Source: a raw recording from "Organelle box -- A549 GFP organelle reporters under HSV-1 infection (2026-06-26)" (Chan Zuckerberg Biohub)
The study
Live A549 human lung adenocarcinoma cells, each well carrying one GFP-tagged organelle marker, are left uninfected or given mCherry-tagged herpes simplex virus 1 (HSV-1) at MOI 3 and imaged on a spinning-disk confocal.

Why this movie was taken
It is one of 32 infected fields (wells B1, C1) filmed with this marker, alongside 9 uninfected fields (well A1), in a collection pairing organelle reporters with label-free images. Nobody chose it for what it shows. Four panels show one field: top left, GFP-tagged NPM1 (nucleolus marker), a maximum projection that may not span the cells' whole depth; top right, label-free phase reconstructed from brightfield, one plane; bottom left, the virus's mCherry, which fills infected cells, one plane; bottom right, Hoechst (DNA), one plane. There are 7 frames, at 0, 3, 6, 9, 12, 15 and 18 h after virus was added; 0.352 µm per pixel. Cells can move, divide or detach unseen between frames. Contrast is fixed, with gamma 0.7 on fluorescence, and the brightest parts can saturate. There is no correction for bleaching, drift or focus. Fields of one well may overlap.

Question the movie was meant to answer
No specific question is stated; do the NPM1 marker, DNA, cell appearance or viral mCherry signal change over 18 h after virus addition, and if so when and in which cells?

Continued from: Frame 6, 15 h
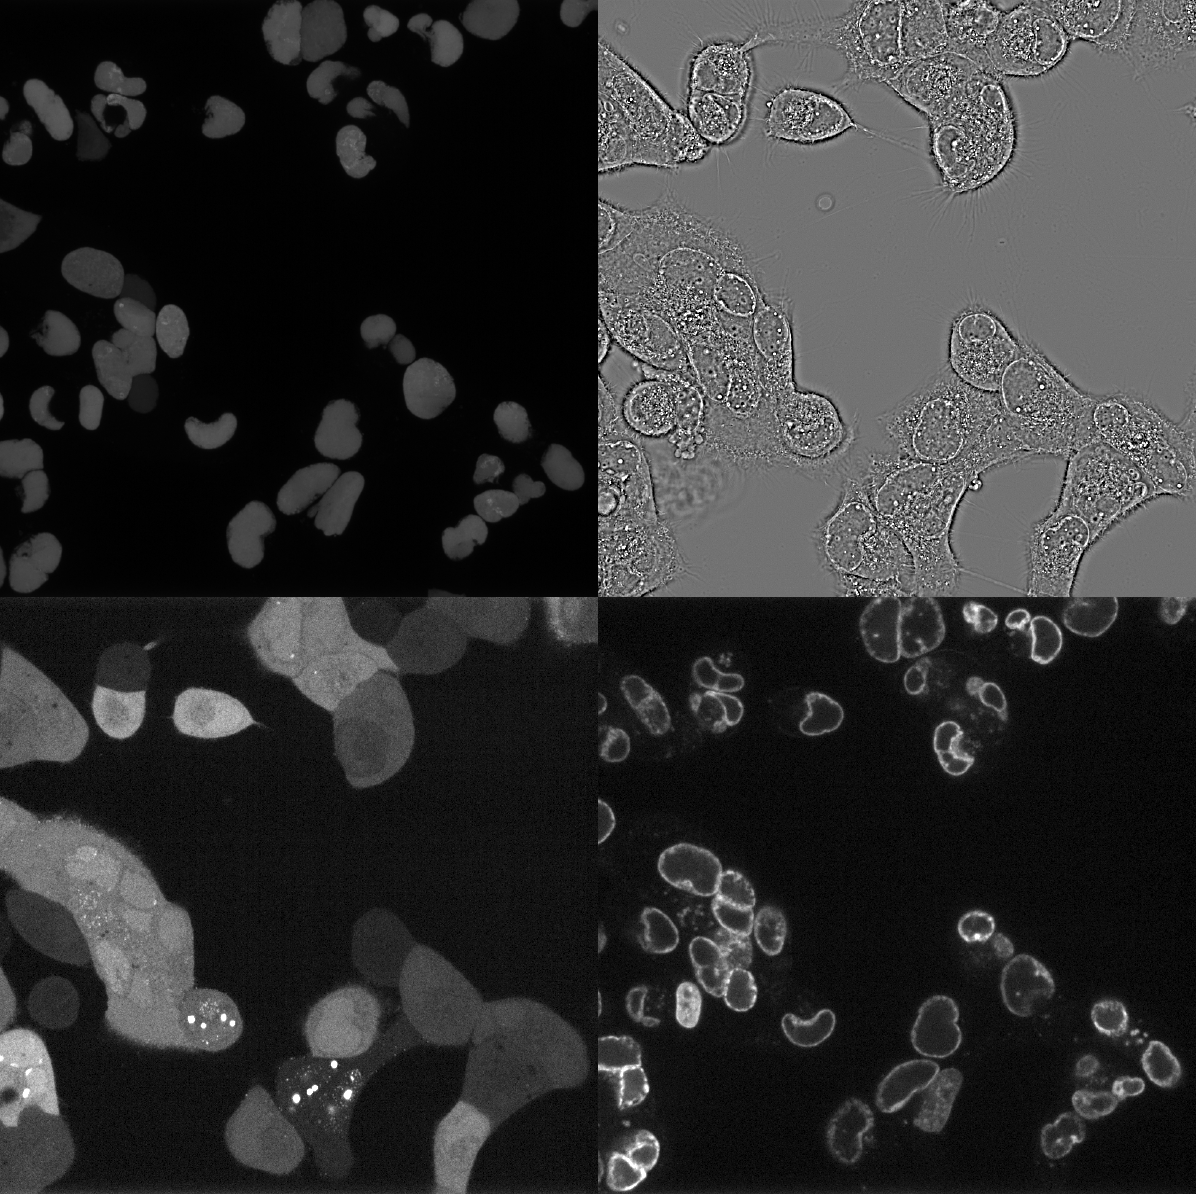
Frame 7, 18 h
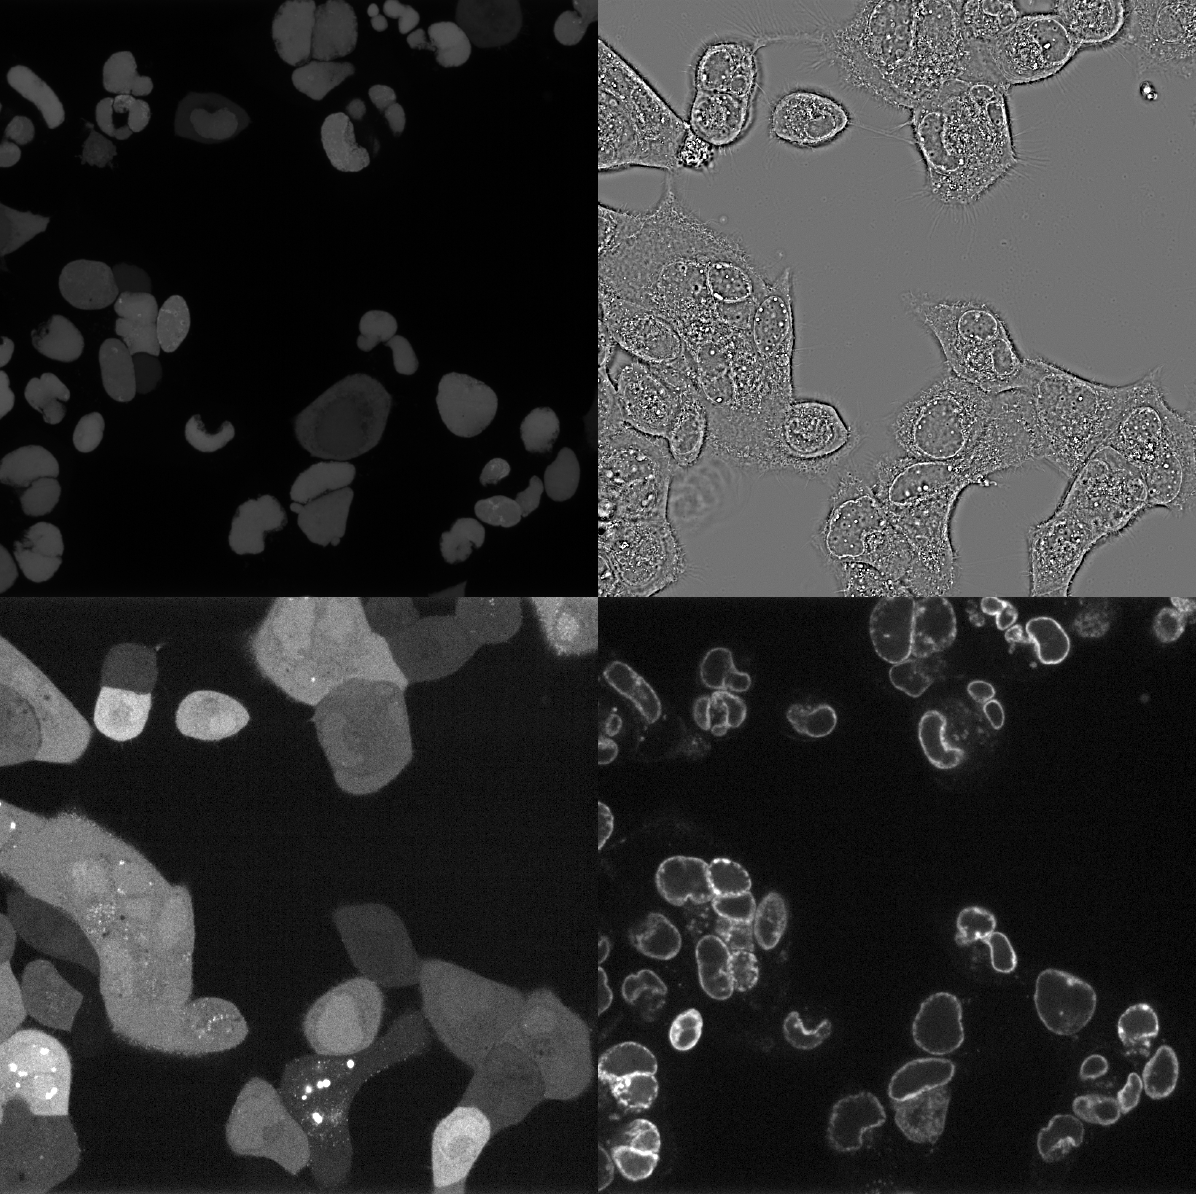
More cells are now losing nuclear confinement of NPM1. In the rounded cell beside the puncta-rich cell, NPM1 was confined to the nucleus at 15 h but now fills the cytoplasm dimly, with the nucleus no brighter than its surroundings. The isolated teardrop cell shows a partial version, with the nucleus still more than twice as bright as the cytoplasm, and a rounded cell at the field's upper edge now has dim NPM1 throughout. The signal spreads over a larger area rather than vanishing from the rounded cell, so this looks like redistribution, not destruction. mCherry gives no matching sign: it was already about 1.3 times stronger in the rounded cell's nucleus than around it at 15 h and has barely changed. Leaky nuclear pores or a damaged envelope would explain the NPM1; altered transport is an alternative. In HSV-1-infected Vero cells, electron microscopy found dilated nuclear pores at 12-16 h (PMC6584977).

Hoechst rims persist around the rounded cell's nucleus and part of the teardrop's, so NPM1 can escape without full dispersal of the chromatin shell; the upper-edge cell has no clear rim in this plane. Most other nuclei still retain NPM1, so this is a late step reached cell by cell.

The punctate cell at the syncytium's lower tip has lost most of its mCherry step and its brightest puncta, suggesting fusion, although rising expression could also equalise them. The upper-left pair still keeps a sharp step.

The small bright nucleus now has a partial rim; the blebbed one keeps filled chromatin. Several rounded cells have spread again, so nuclear takeover does not require permanent detachment.

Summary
HSV-1 replicates in the nucleus, and over 18 h these A549 nuclei changed from host organisation to apparent viral compartments. At 0 h NPM1 sat in bright nucleoli in most cells, though a minority were already diffuse. By 3 h most nucleoli were dimmer and more granular, before any mCherry was detectable. At 6 h mCherry appeared faintly in several cells, most extensively in one multinucleated territory that was probably a syncytium, and the first clear Hoechst rims formed there and in a bright pair at the field's edge. By 9 h rims around dark interiors were common in the syncytium and present in separate cells, consistent with replication compartments pushing chromatin outward. At 12 h dim mCherry and rims had spread across most of the field; by 15 h most nuclei had nearly uniform NPM1 and many were indented. NPM1 had reached the cytoplasm of one cell by 15 h and of several by 18 h. Cells retracted from 6 h, but some later spread again, so contraction was partly reversible.

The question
All four readouts changed, at different times in different cells. NPM1 began to leave nucleoli by 3 h and was nearly uniform in about 45% of nuclei at 12 h and 70% at 15 h. Cell retraction was clear at 6 h. mCherry appeared at 6 h, rose sharply at 9 h and reached most cells by 12-15 h. Hoechst rims began at 6 h and dominated by 12 h; the small bright nucleus gained only a partial rim at 18 h, and the blebbed one stayed filled. Three uninfected fields kept bright nucleoli, filled chromatin and no mCherry for 18 h, and their cells spread to close gaps. Two infected fields in another well changed as here. NPM1 loss and retraction are therefore associated with infection, not with Hoechst or light alone. The viral cause is not identified, the controls come from one well, and 3 h gaps make some cell identities uncertain.

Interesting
1. *NPM1 loosens before reporter or rims are visible.* Nucleolar contrast fell by about a quarter by 3 h, against 5-7% in uninfected cells. Early viral proteins may disturb nucleoli before replication compartments expand; UL24 can relocalise NPM1 by itself (PMC3019417). The order and the link to infection are fairly sure, the factor unsure. Block viral DNA synthesis with acyclovir, measure rRNA synthesis and stain early viral proteins at 1 h intervals.

2. *NPM1 enters the cytoplasm late while the chromatin rim can persist.* Nuclear pores or the envelope may leak, or transport may change. mCherry was already nuclear-enriched in the rounded cell before NPM1 left, so it does not report leakage. Redistribution is clear in at least two cells; the mechanism is uncertain. Image an import reporter and lamin at minute intervals.

3. *A rimmed and a filled nucleus appear to share one mCherry-puncta-rich cell.* Their cells were separate at 9 h and had probably fused by 12 h, yet the filled nucleus did not follow by 18 h. It may have been infected late or be restricted; the cells may instead overlap. Puncta also occur in strongly expressing cells, so their uptake from neighbours is only a guess. Image a membrane marker in depth, and stain ICP8 and lysosomes.

